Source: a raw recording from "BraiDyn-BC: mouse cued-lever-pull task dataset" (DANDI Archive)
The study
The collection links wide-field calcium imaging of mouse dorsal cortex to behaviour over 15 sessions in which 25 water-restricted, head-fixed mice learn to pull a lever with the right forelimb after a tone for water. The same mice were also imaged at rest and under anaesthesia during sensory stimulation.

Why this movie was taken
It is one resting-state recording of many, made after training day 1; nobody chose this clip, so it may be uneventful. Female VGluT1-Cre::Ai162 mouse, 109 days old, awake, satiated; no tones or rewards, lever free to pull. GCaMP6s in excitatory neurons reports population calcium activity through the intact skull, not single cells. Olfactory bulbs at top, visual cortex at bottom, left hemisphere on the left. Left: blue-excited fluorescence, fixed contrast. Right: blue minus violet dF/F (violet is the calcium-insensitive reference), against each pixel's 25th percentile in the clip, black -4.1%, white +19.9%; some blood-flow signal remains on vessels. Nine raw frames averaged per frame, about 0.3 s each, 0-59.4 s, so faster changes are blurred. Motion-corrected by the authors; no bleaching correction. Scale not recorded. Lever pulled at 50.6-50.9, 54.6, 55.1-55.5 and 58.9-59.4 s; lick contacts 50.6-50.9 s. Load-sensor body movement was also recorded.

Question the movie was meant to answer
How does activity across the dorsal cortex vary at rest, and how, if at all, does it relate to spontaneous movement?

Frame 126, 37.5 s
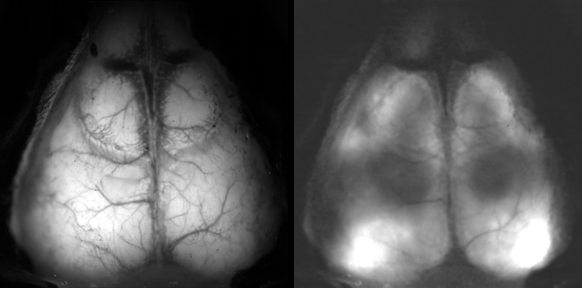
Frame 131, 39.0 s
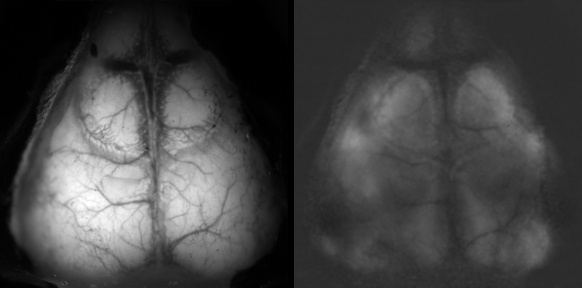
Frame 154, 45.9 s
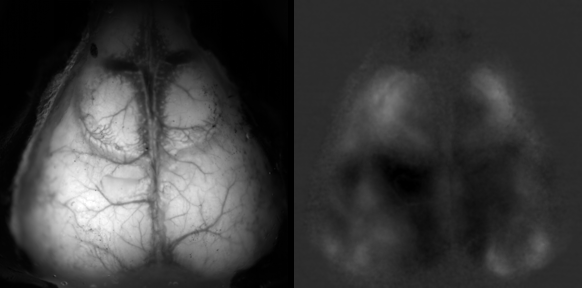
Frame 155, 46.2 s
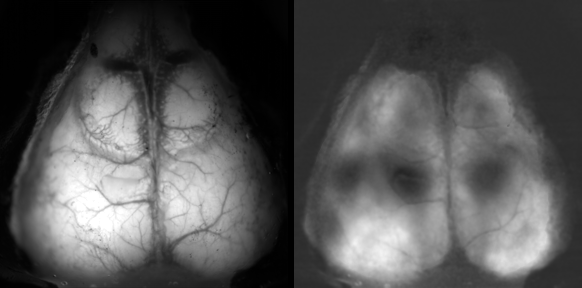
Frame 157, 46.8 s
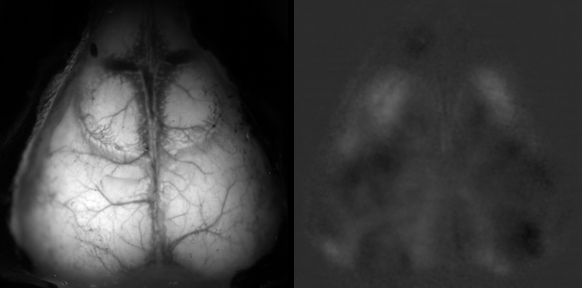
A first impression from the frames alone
The paramedian patches invert from weak islands to the only active cortex after the double pulse, with no recorded movement. Seen: at 37.5 s the patches are dark islands inside a strongly active cortex. At 40.5 s, after the 38.4 s pulse, nearly all other cortex is at or near the display floor and these patches, with adjoining lateral tissue, are the main area above baseline. At 42.3 s they join a posterior event while the body moves. The load sensor was at rest (about 0.5) before 42 s, so limb feedback does not readily explain the 40.5 s state. Inference: limb-trunk cortex may be exempt from both the shared excitation and the following suppression. Tissue that was not excited would also escape delayed vasodilation, so a purely vascular account could produce the same negative image.

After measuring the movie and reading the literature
Limb touch cortex spared one cortex-wide dip
After one strong double burst of activity in a resting mouse, most of the imaged cortex dipped below its usual level for about two seconds while the limb touch areas dipped little or not at all, so they looked like the only active spots; this followed one of the clip's six cortex-wide dips, was not seen in full in five other movies, and its cause is unsettled.

This is one event. It follows 1 of 6 cortex-wide dips in the clip and is not seen in full in any of five other movies. The cause is untested: no video, no raw violet and no electrophysiology were available.

Before 38.5 s this resting mouse shows strong bilateral pulses over most of dorsal cortex, with weaker islands over limb somatosensory cortex. From about 39.6 to 41.4 s the contrast reverses. Limb minus rest moves from about -5 to +3.5 points in both hemispheres, without image motion or duplicated frames.

The patches do not become active. At 40.5 s they sit at their 46th percentile, far below their 15% movement peak, while 64% of the remaining cortex is more than one robust SD below its median. Even 'level' depends on the correction: limb is at z -0.61 in raw blue, -0.89 after regression, +0.08 at 1:1 and +0.71 at gain 2.5. Limb always exceeds the rest. Nor were the patches exempt from the pulses: they rose 1.7 and 2.7 points, about half the rest.

Could processing have made it? Partly. Scaling each pixel to its own 25th percentile makes a resting patch look bright, zero-lag subtraction sets the depth of the dip, and 0.3 s averaging and display clipping blur and compress the pulses. The order, limb above rest, is in raw blue too, so the subtraction did not create it. The one-minute excerpt sets the baseline and the count of events.

Why the others dipped is open. Within this event tissue that fired more dipped more (r = -0.61), and inferred violet drops earlier and most in strongly recruited areas, as a mixture of neural lull and delayed blood volume would give. Against this, the relation appears in only 1 of 6 troughs here and 7 of 49 elsewhere, and limb lies 1.86 points above the line. A slight movement or arousal change is a serious rival: the 7 isolated frames elsewhere with a similar contrast all follow recorded movement, and olfactory-bulb signal was climbing.

Stable limb exemption is contradicted: limb and rest fall together at 3.9, 9.0 and 33.3 s, limb falls further at 47.7 s, and in 13 comparable dips elsewhere limb never stays above its 25th percentile, though in one it exceeds the rest by 1.6 points.

The nearest paper opened reports positive spontaneous limb motifs, and the retrieved source text does not analyse rest events. What is left is one unexplained contrast event of low interest.

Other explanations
1. Mainly a vascular or correction echo (about 25%). For: blue anticorrelates with later violet (r = -0.44 at 1.2 s); the depth of the dip and the limb level both depend on correction gain. Against: limb exceeds rest at every gain 0-2.5 and after per-pixel regression. The vessel-based gain estimate was unreliable (ratios -0.83 to 5.1), so this is not excluded.
2. Slight movement, preparation or arousal holding limb cortex up before the 42 s movement (about 20%). For: limb cortex is strongly movement-driven; all 7 isolated frames elsewhere with limb level and rest dipped follow, within about 4 s, a movement bin of 1.1 or more; olfactory-bulb signal climbs 1.1 to 3.4% from 40.2 to 41.4 s. Against: limb does not rise above its median until about 41.7 s; load sensor at rest. Video not available.
3. Chance regional fluctuation with no special link to the pulses (about 10%). For: 1 event only. Against: bilateral, 7 consecutive frames.
4. Stable exemption of limb-trunk cortex from excitation and suppression (about 4%). For: the residual above the amplitude line. Against: limb rises at both pulses; 1 of 6 troughs here, 0 of 13 elsewhere.
5. Image motion or spliced frames (about 1%): a check argues against both.

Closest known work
Nearest opened: PMC7026117 (by keyword). Same: limb somatosensory cortex shows its own spontaneous patterns in quiet wakefulness. Differs: positive voltage-dye motifs matching sensory responses, not a shallower dip after a wide event. Left as new: one event of that dip contrast.
PMC5604087 (opened by keyword): large brief, mostly bilateral wide-field events in several GCaMP6 lines, largest antero-laterally. Same: brief bilateral large events. Differs: the passages read do not mention Ai162, Slc17a7-Cre;Ai95 mice were negative (0/7), and no spared limb patch or trough is described; not evidence that these pulses are epileptiform.
PMC7758068 (opened by keyword): head-fixed mice often fall asleep, with blood-volume changes 2-5 times sensory ones. Same: large vascular swings in still mice. Differs: no limb contrast in what was read.
PMC8802326 (opening only): movement and arousal dominate spontaneous signals and must be monitored.
PMC5648115 (opening only): calcium functional connectivity.
No paper found describing this pattern; ten title-and-abstract searches are a shallow test.

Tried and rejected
Vessel-contrast estimate of vascular gain: unstable, not used. A general law of trough depth on event amplitude: fails in 5 of 6 main troughs and 42 of 49 elsewhere (similar in a check with peak amplitude). Troughs in other movies with limb above rest mostly follow larger limb than rest activity, hence probably slow decay; separated out in a check. Visual-cortex violet spikes of about +6% at 36.3 and 37.5 s are display clipping. My first claim that limb cortex simply stays at its usual level is narrowed: it holds at gain 1 only; with raw blue or regression it dips, less than the rest.

